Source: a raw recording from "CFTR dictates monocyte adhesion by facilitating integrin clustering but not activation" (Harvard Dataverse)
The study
The authors ask how the chloride channel CFTR, mutated in cystic fibrosis, bears on monocyte adhesion and integrins. This collection holds flow-chamber recordings from three experiment days, with or without the chemokine CCL2 and with 0, 10 or 50 uM CFTR inhibitor, for comparing cell behaviour between conditions.

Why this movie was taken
It is one field of the condition without CCL2 (inferred from the folder label) and without inhibitor, 15 September 2022. 'Rolling' names the assay, not what each cell does. The monocytes' source is not recorded for this assay; other folders use human blood monocytes. The paper describes a chamber coated with P-selectin and ICAM-1. The image is a single greyscale transmitted-light view with DIC-like relief; nothing is fluorescent, so integrins cannot be seen. Dark bands at top and bottom appear to be channel walls. Flow direction is not recorded here (right to left in most recordings of the study); shear stress and time since perfusion began are unknown. Field 512 x 512 px, about 0.97 um per pixel (inferred). 200 frames, 0.3 s apart, 0 to 59.7 s: every third of 600 raw frames, timed from the authors' sheets, with fixed contrast and no registration or shading correction. No addition during filming is recorded.

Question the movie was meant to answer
How do individual monocytes behave on the coated surface over one minute, and does this vary between cells or over time?

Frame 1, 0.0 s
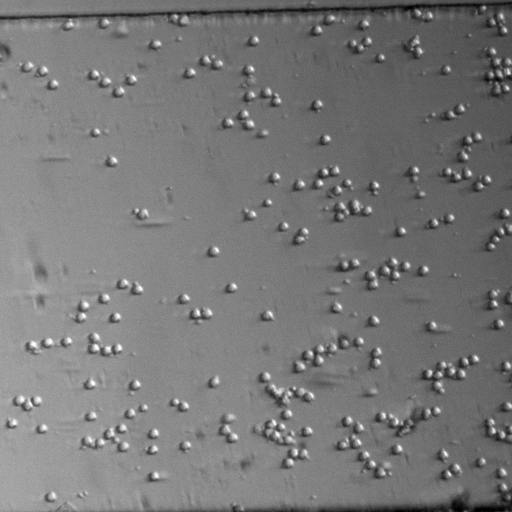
Monocytes are being carried by flow over a surface that mimics inflamed endothelium, coated according to the paper with P-selectin and ICAM-1. In other work, monocyte PSGL-1 forms short-lived bonds with P-selectin, so a cell captured from the stream rolls as bonds form at its front and break at its rear. Firm arrest requires integrins, mainly LFA-1 and Mac-1, to shift to a high-affinity state and grip ICAM-1, a shift that chemokines such as CCL2 normally trigger. Here CCL2 is absent and CFTR is not inhibited, so the field shows baseline adhesion.

Many cells have already been captured: well over a hundred sharply outlined, round bodies about 11 µm across lie on the surface. They look compact rather than spread and crawling, but a single frame cannot separate arrested cells from slow rollers. A few blurred streaks parallel to the channel walls are probably unattached cells moving fast during the exposure, so flow is likely on. Many bound cells sit in short chains and clusters, perhaps because attached cells catch passing ones through PSGL-1 and L-selectin, though patchy coating or pre-formed aggregates could do the same. The smaller particles may be platelets or debris.

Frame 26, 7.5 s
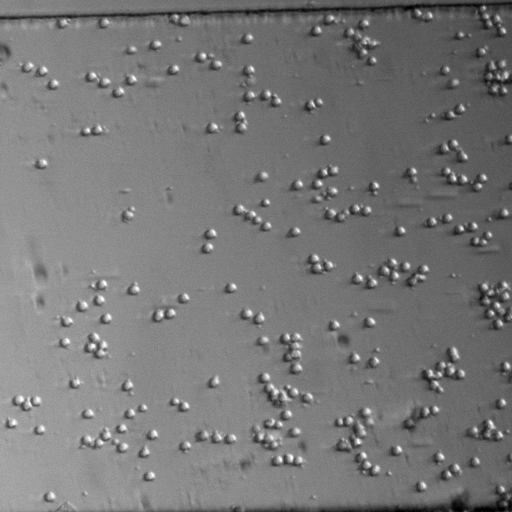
Monocytes are sorting into cells that hold and cells that let go, with flow driving the loose ones leftward. Many barely move over 7.5 s, including an isolated cell mid-channel and a trio near the left edge. Others move in steps: one solitary cell held for about 5 s, released, and was probably the blurred body that came to rest about 70 µm downstream. A pair lurched forward early, then held. Such stop-and-go motion suggests that a few short-lived bonds, probably PSGL-1 to P-selectin, failed together before new ones caught the cell. The stationary cells may have more bonds or some active LFA-1 or Mac-1; this view cannot tell.

Bound cells also seem to catch others: a newcomer settled beside a stationary cell by 2.4 s and stayed, and a group near the right edge grew. A diagonal chain near mid-channel compacted into a column as it shifted downstream, so clusters are dynamic, and patchy coating alone would not explain them.

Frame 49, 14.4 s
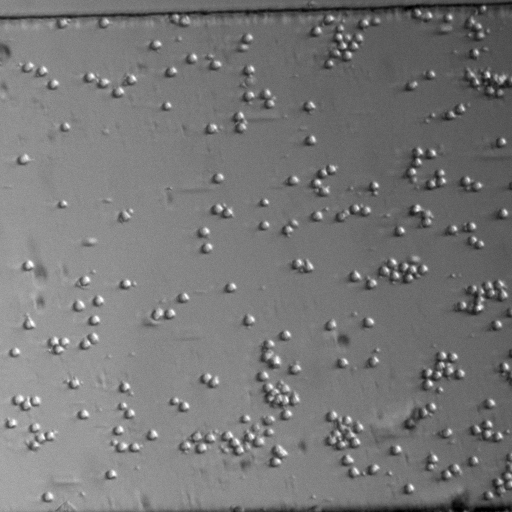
Captured groups are now reorganising while flow pushes on them. In a row of three near the lower wall, the downstream cell stays almost fixed as its neighbours swing round beside it into a knot. A mid-channel group tips nearly upright by 9.9 s, then lies flat again about 15 µm downstream, where two bodies hold from 12 s. Such pivoting suggests that one or two cells carry the surface bonds while the others hang on by cell-cell contacts, perhaps PSGL-1 to L-selectin. Loose chains near the lower wall also pack into a tight raft, probably because drag pushes upstream cells against slower ones.

Single cells remain stop-and-go: the isolated cell near the left edge moved about 18 µm by 9.9 s, then held, while another jumped about 30 µm within 1.2 s and then only crept. The left-edge trio still holds. All stay round, so durable holding here occurs without visible spreading; this neither shows nor excludes integrin involvement.

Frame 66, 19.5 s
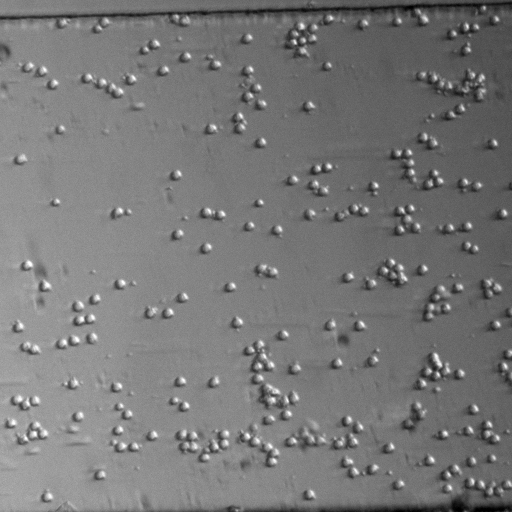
Flow is beginning to pull harder on the monocytes, and cell-cell contacts prove as reversible as surface contacts, so clusters stretch, shed and split. The longer streaks left by free cells grow from about 33 to 50 µm, and the median creep of bound cells rises from near zero to about 0.8 µm/s, as expected if each bond carries more force. The tight raft near the lower wall unrolls from 17.7 s into a row leading downstream, so the packing seen earlier was only temporary. A group near the right edge divides, its leading cells travelling downstream while a trio remains behind. A cluster near the upper wall rolls about 40 µm in 5 s, leaving one cell almost exactly where it was. That cell probably has stronger surface bonds than its neighbours, and drag breaks whichever link is weakest.

A mid-channel pair flips between 15.3 and 16.8 s, one cell blurring as it probably swings over its partner, then catches again about 30 µm on. Two single cells also jump about 30 µm within 0.9 s after near-stillness. Meanwhile the left-edge trio and several single cells still hold, so differences between cells persist without added CCL2.

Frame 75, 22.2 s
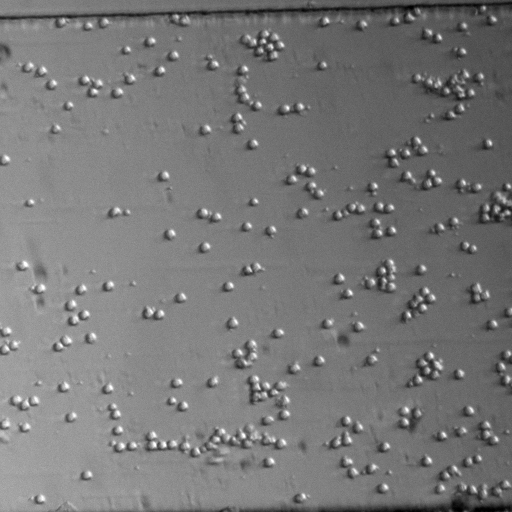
Flow over the monocytes is strengthening quickly, so their bonds carry more force and nearly all of them start to creep together. Free cells' streaks lengthen to about 60 µm by 21.0 s and beyond 100 µm by 22.2 s, while the median speed of bound cells rises from about 0.8 to nearly 3 µm/s. The likely cause is a rise in pumped flow, although none is recorded.

Some bound singles let go and are recaught within a second. One at upper left smears at 19.5 s, travels at about 100 µm/s and lands alone about 80 µm downstream by 20.4 s. Another releases after 21.0 s, passes a diagonal group and settles near a solitary bound cell by 22.2 s. Recruitment from the stream also occurs: a long streak crosses a stationary single at 21.6 s, and by 21.9 s a newcomer is lodged just downstream of that cell. Fast PSGL-1 to P-selectin bonding could explain these catches; monocytes are also known to tether to adherent ones through L-selectin and PSGL-1 (PMC6527602).

The upper-wall cluster advances about 33 µm while changing shape, and a knot of ten or so cells enters at the right edge after 21.6 s. Near the lower wall, combined groups stretch into a long row. The left-edge trio has still barely moved, so its bonds bear the extra load so far.

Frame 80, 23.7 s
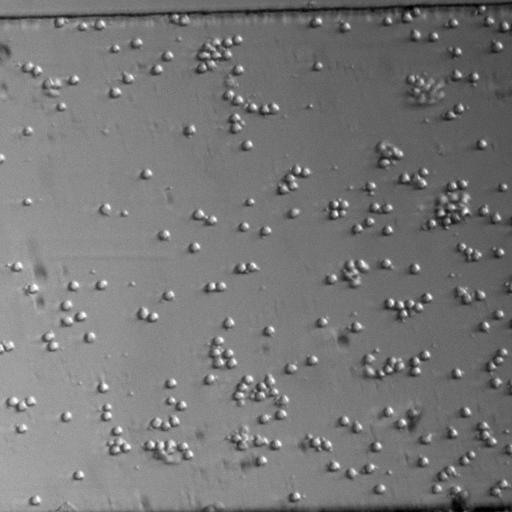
The monocytes as a population have shifted to faster rolling under the stronger flow: the median speed of bound cells peaks at about 3.5 µm/s near 23.4 s, against 0.3 µm/s or less during the first 15 s. Free cells now pass too fast to leave more than faint, long streaks. Clusters respond by lunge-and-catch, their cells tumbling over one another as drag pulls on a few anchors. The upper-wall cluster mostly holds until 22.8 s, smears at 23.1 s, then catches about 40 µm downstream. In a mid-channel group, a blurred arc of cells swings over the front at 23.1 s and lies along the surface by 23.4 s, probably making new bonds there while rear bonds fail. The large knot from the right edge also advances about 45 µm, its blurred upper cells apparently piling over lower ones slowed at the surface.

Weak links keep breaking: the long lower row parts into three bunches, and another advancing cluster leaves one cell behind.

Many single cells meanwhile crept about 5–15 µm, and even the left-edge trio moved roughly 3 µm. Its bonds are probably slipping under the added force, which would fit transient selectin bonds but does not exclude integrins.

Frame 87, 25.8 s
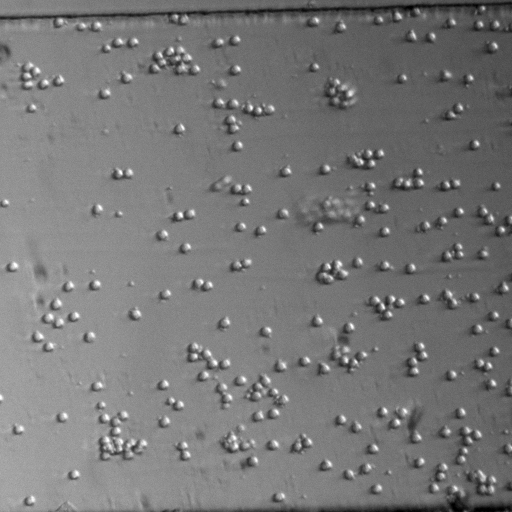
The largest knot is outrunning the single cells, probably because bodies stacked into faster flow add drag while relatively few cells grip the surface. It creeps at about 20 µm/s until 24.6 s, then advances at roughly 80 µm/s as more bonds presumably fail. By 25.5 s it meets a nearly stationary foursome, which has vanished into its blurred mass by 25.8 s. A pair in its path reappears behind it almost unmoved, probably thanks to stronger surface bonds. Many single cells meanwhile move 0–10 µm, so collisions can dislodge cells that flow alone was moving little.

Elsewhere, the cluster near the upper right alternates hops with near-holds, while a lower-right group compacts, smears at 25.5 s and catches again. A mid-channel group of five scatters, but two bunches near the lower wall re-fuse. The left-edge trio, almost still at weaker flow, lets go at 24.0 s: two cells are swept off and the third creeps out of the field. Its bonds were therefore probably enough for the earlier drag but not for the present one, which fits selectin-dominated adhesion, though integrins remain unseen.

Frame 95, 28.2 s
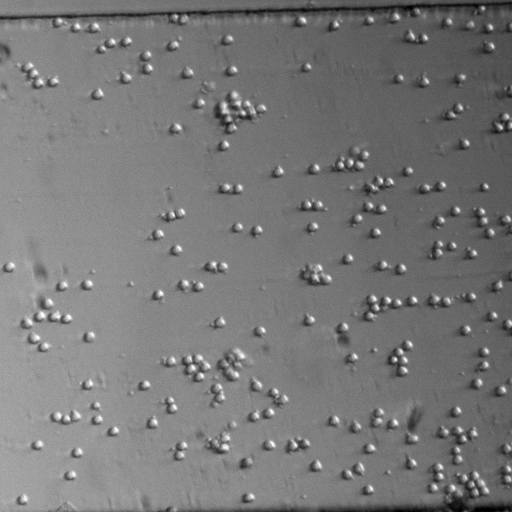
Large clusters are now tearing free altogether under the stronger flow, and those that stay near the surface sweep up bound cells as they go. The largest knot catches briefly at 26.1 s, smears about 140 µm downstream by 26.4 s, roughly 450 µm/s, and is gone from the field by 26.7 s. Several single cells along its path vanish in the same interval, probably through collision, though a small remnant stays bound where it had paused. The upper-left cluster lurches about 45 µm by 27.0 s, pauses until 27.6 s, then streaks away by 27.9 s, leaving a few cells behind; the lower-left raft also departs.

Another knot rushes through the lower half at over 200 µm/s, apparently gathers up a bound group, and by 27.0 s is caught against cells ahead. The upper-middle cluster similarly fuses with a chain downstream. Bound cells can therefore act as brakes as well as passengers, probably through added cell-cell contacts.

Many singles meanwhile move under 15 µm, one at lower left scarcely at all, so cell-to-cell differences persist.

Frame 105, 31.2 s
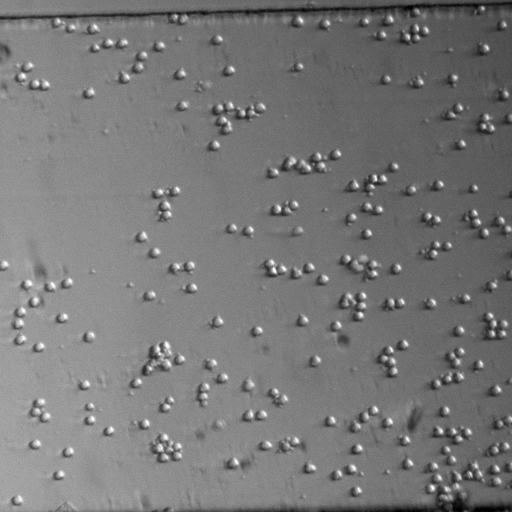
Surviving clusters are mostly re-anchoring rather than tearing free, so more cells end up touching the surface. The upper knot has thinned by 28.8 s into a flat, branched row that barely advances afterwards; its missing upper bodies presumably washed away. A mid-channel clump unrolls about 35 µm downstream, its leaders blurring at 30.3 s and catching by 30.6 s, while its rear cell shifts only about 3 µm. Flattening should give each cell its own selectin bonds and less drag, but it reverses: a nearby row folds into an upright bunch by 30.6 s.

Weakly held groups meanwhile collect others. Two lower knots fuse by 29.1 s, leaving a few slower cells behind, and another group overtakes a pair, forming a rosette that slows from 30.3 s. A pair travelling at 60–80 µm/s brakes near a bound pair at 29.1 s, then creeps about 7 µm in 2 s.

Singles remain stop-and-go: one jumps about 23 µm after 30.6 s, while the lower-left holder stays put.

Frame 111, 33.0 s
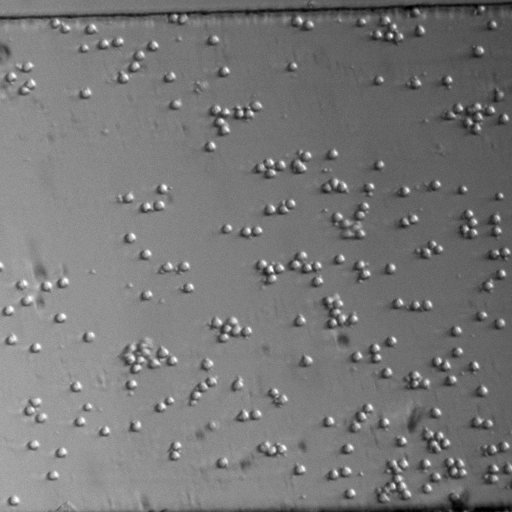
The monocytes are trading partners as groups fragment and bound cells catch the pieces. The rosette that had slowed near the lower wall spreads out, splits by 32.1 s and loses its leading cells by 32.4 s; a pair at its rear stays almost in place, so slowing was not secure arrest. A fast group snags on bound cells near the right edge at 32.1 s, then swings free at 32.7 s, apparently leaving two cells there. By 33.0 s its blurred bodies have probably reached two bound singles about 100 µm downstream.

Between 32.4 and 32.7 s, several cells also arrive beside two mid-channel singles, forming a cluster of about seven that then holds. An upstream group at the same level loses about three cells in that interval, a possible source. Cell-cell bonds, perhaps PSGL-1 to L-selectin, may aid such capture, alongside P-selectin.

Pairs break too: one leading cell releases while its partner stays put. Most singles still creep, and one at lower left barely moves.

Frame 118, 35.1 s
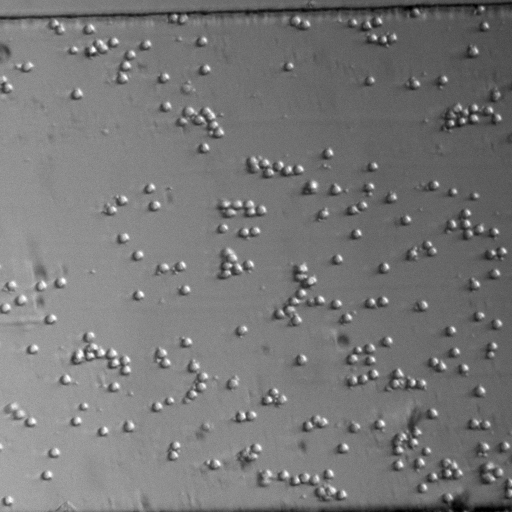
Added cells give a monocyte group no lasting hold, whereas single cells with their own surface bonds continue creeping. The mid-channel cluster of about seven, which I said was holding, lurches downstream at 33.3 s but leaves one cell behind; that cell then moves only about 5 µm in nearly 2 s. The rest catch by 33.6 s, smear again at 34.8 s and have largely disappeared by 35.1 s. Probably only a few members had been anchoring them.

Meanwhile, a group just upstream reaches a nearly stationary single by 33.3 s and slows into an arc around it, drifting about 20 µm over the next 1.8 s. Another loose group overtakes a trio by 34.2 s, and from 34.5 s about six cells barely move in a flat double row. Near the lower wall, passing cells also settle into a row. Flattening again accompanies slowing, consistent with more selectin bonds sharing the drag, though integrins could contribute.

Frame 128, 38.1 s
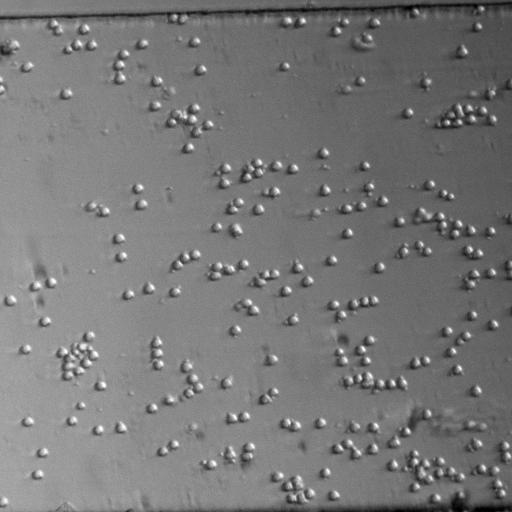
Monocyte clusters are being pared down to their best-anchored cells, and some freed cells are quickly recaptured. At lower left, one cell barely moves while its curved group folds beneath it into a compact patch, mostly between 37.5 and 38.1 s. A trio near the left edge loses its leaders but keeps its rear cell. The flat double row I described as barely moving is already breaking up by 35.7 s, so flattening gave it no durable hold.

Release and capture can be abrupt: a nearly stationary single streaks away at 37.5 s and has probably settled behind a bound pair, roughly 50 µm downstream, by 38.1 s. A tumbling group also reaches a slower trio and joins it in a row by 37.2 s, which then scarcely shifts. Cell-cell contact may assist both captures, alongside P-selectin. Meanwhile the flat upper-right cluster creeps only about 7 µm in 3 s, so group size alone does not set speed; the number of working surface bonds probably matters more.

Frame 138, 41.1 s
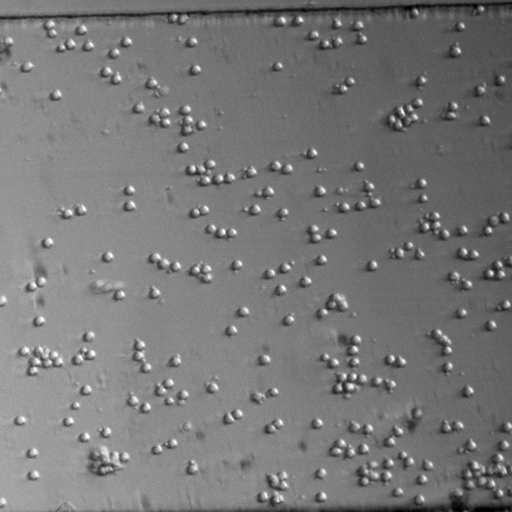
The monocytes with the firmest grip are surviving contact that strips away their neighbours. A large knot streaks through the lower half at roughly 200 µm/s, catches by 39.0 s beside a bound pair, creeps until 39.6 s, then lunges about 125 µm by 40.2 s. A small group in its path disappears, presumably swept up, yet one cell there and two pairs touched or skirted by the knot remain after shifting only about 5–15 µm. Strong surface bonds would explain this, though height and angle of contact also matter.

Capture can also undo itself. Two newcomers lodge beside the middle cell of three slow singles by 40.2 s; by 41.1 s all three of these bodies are gone, and a blurred streak lies just past the downstream single, which stays where it was. The upstream single also stays bound, so the newcomers' release took only one of the cells they had joined.

The flat upper-right cluster that had been creeping smears at 39.0 s, bunches up and sheds cells, ending about 60 µm downstream, so its hold was temporary too. At lower left, the compact patch unrolls and splits while its near-stationary cell stays put, consistent with persistent differences in anchoring.

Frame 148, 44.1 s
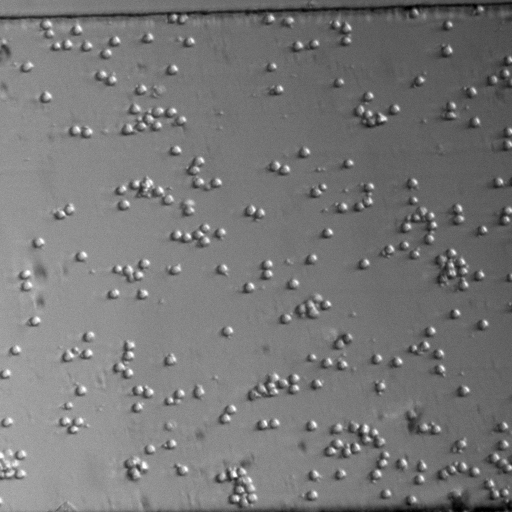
Flow is repeatedly peeling monocyte groups off the surface, but many are recaptured within a second, often beside slow cells. A double row near the lower wall piles up by 41.7 s, smears at 42.0 s, then lies as a long row from 42.6 s and barely moves. One cell left behind shifts only about 10 µm, so it was probably better anchored.

A mid-channel row folds into a clump by 42.6 s, swings forward, and lands by 44.1 s, about 50 µm on, against a slow single. Near the right edge, arrivals pack into an upright cluster of about ten that nearly stops from 43.5 s. Cell-cell contacts may help both catches, but a pair also lodges in open space by 43.2 s, so the surface can capture unaided.

The lower-left knot pauses between lunges while crossing two singles, and a raft above it leaves the field. One cell nearby stays essentially fixed, perhaps through integrins or simply more selectin bonds.

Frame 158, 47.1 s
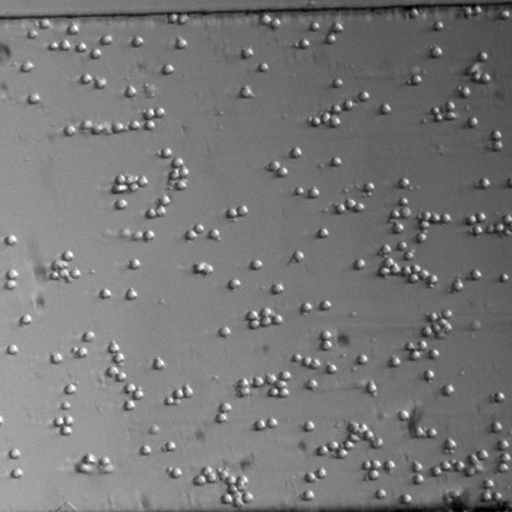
Drag is pulling the monocyte groups apart while their best-anchored cells creep on. The lower-left knot leaves by 44.7 s, uncovering the two singles it had just crossed; both are still bound and then shift only about 5 µm, so a passing group need not dislodge cells beneath it. The upright cluster near the right edge creeps until 45.6 s, then topples, reaching a diagonal row about 50 µm downstream by 47.1 s, so its near-stop was temporary. Near the lower wall, one end of a column barely moves as the rest swings downstream, suggesting a few surface-bound cells carry the load.

Mid-channel, a group piles up against a slow single, then tips forward about 20 µm between 46.2 and 46.5 s. It lands flat and nearly holds, leaving two cells behind; flattening probably gives more cells P-selectin contact. Another group races in after 46.5 s and is sharply outlined beside a near-stationary single by 47.1 s, so bound cells may still aid capture.

One lower-left single stays essentially fixed; whether selectins or integrins hold it remains unresolved.

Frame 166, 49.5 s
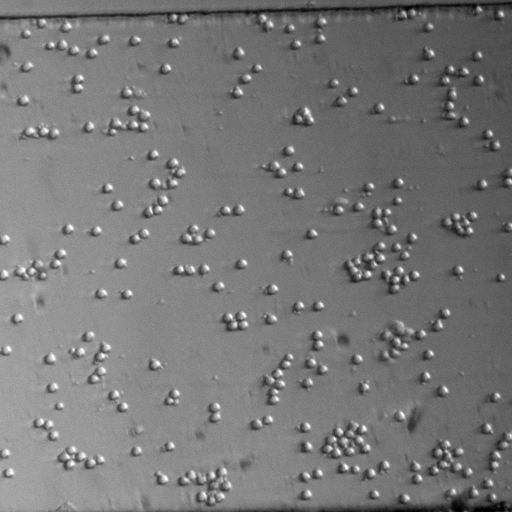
Monocytes are being caught where others already hold, while the least-anchored members of groups peel away. Right of mid-channel, a group smears at 48.6 s, and by 49.2 s it is packed behind a single that has scarcely moved and holds through 49.5 s. At about 48.6 s, blurred cells race past another single; they are probably the two resting beside a bound pair roughly 90 µm downstream by 49.2 s.

A group of five pivots at 48.0 s and lands as a flat foursome about 20 µm on, leaving one creeping cell. The upper-left row sheds three or four leaders, recaught some 30–40 µm downstream by 48.0 s, whereas a nearby bunch vanishes in the same interval except for one cell. Near the lower wall, an arch folds into a compact raft as rear cells catch its near-stationary front.

Recapture remains provisional: a lower-right cluster fuses by 49.2 s, but bodies are already blurring over it at 49.5 s. The lower-left single still does not move, showing that grip varies between neighbours without added CCL2.

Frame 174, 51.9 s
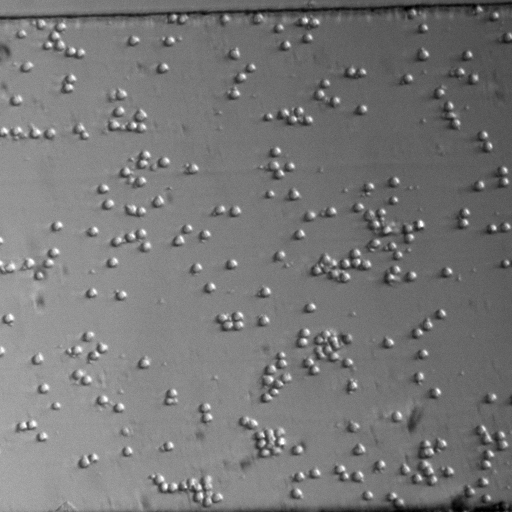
Monocyte groups are rolling by turnover: fresh cells swing down to the surface, rear links fail, and well-anchored members drop out. The compact raft near the lower wall loosens, advances at about 60–80 µm/s from 50.7 s, then slows beside a creeping pair by 51.9 s, roughly 70 µm downstream. It leaves two cells where it had been and passes two bound singles; one stays nearly in place, while the other is probably swept up.

The cluster whose bodies were blurring at 49.5 s lands as a flat row by 50.4 s and nearly holds, then folds upright by 51.6 s, leaving one rear cell. Flattening again slowed it only briefly.

Near the right edge, a group releases around 50.7 s and probably rejoins bound cells downstream, leaving a pair. At lower left, about five leaders vanish by 51.0 s, but their rear pair shifts only about 7 µm. A mid-channel foursome also creeps intact about 5 µm, and the lower-left single remains fixed, consistent with grip depending on surface bonds rather than group membership.

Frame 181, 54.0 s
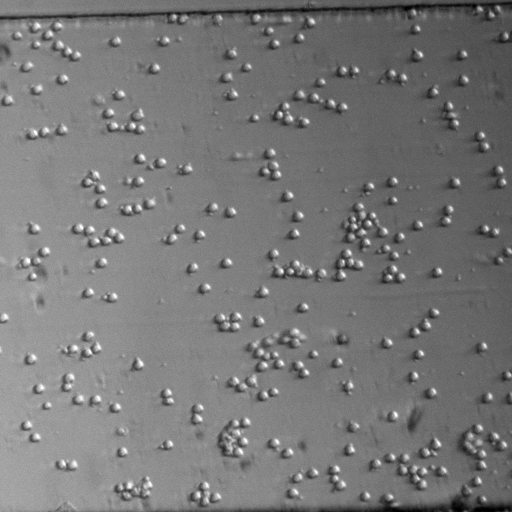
Drag is splitting the monocyte groups at their weakest links, sending the front cells ahead while better-anchored members stay behind. Right of mid-channel, about six cells smear away from a group at 52.2 s and catch roughly 40 µm downstream by 52.5 s, then nearly hold; a foursome remains where they had been. An oblique column below loses three cells at 52.8 s, which are recaught about 30 µm on, while a pair at its base shifts only a few micrometres. A row at the lower wall likewise releases its leaders around 53.4 s, but its five rear cells stay put.

Landings within 0.3–0.6 s fit fast selectin rebinding, perhaps with cell-cell help. The compact raft near the lower wall continues at only about 20 µm/s, folding into an arc, so it had slowed rather than stopped. A knot above it unrolls by 53.4 s, then smears again at 54.0 s. The mid-channel foursome still creeps intact, about 2 µm, so group membership alone does not make cells unstable.

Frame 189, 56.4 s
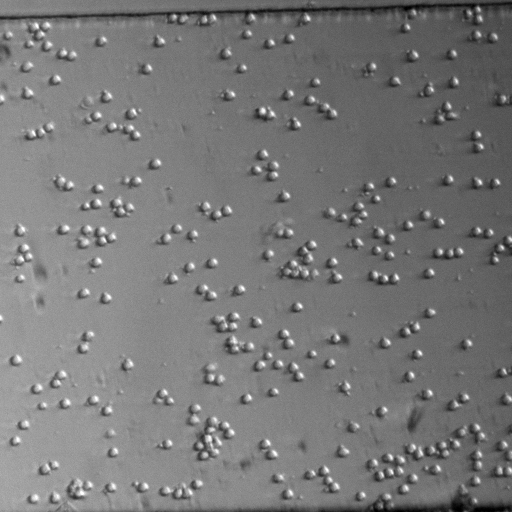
Monocyte groups are leapfrogging: cells left behind in one lurch release in the next and catch against those ahead. Right of mid-channel, the foursome I described as remaining loses about three cells at 54.3 s, and by 54.9 s they are piled behind the nearly stationary row that had left them. One upstream neighbour shifts only about 3 µm. The smeared knot lower down regathers, then lunges about 25 µm at 55.2 s, leaving a pair behind. It lands beside the creeping mid-channel foursome and nearly holds, again consistent with bound cells aiding capture.

Unrolling lets other groups settle. A blurred knot near the right edge spreads into a long oblique row by 54.9 s that still holds at 56.4 s, and an upright trio tips flat by 56.1 s, probably gaining P-selectin contacts. The compact raft slows to about 8 µm/s near a bound pair.

Release continues: a trio smears at 56.1 s, while several cells at lower left depart, leaving two whose rear member is essentially fixed.

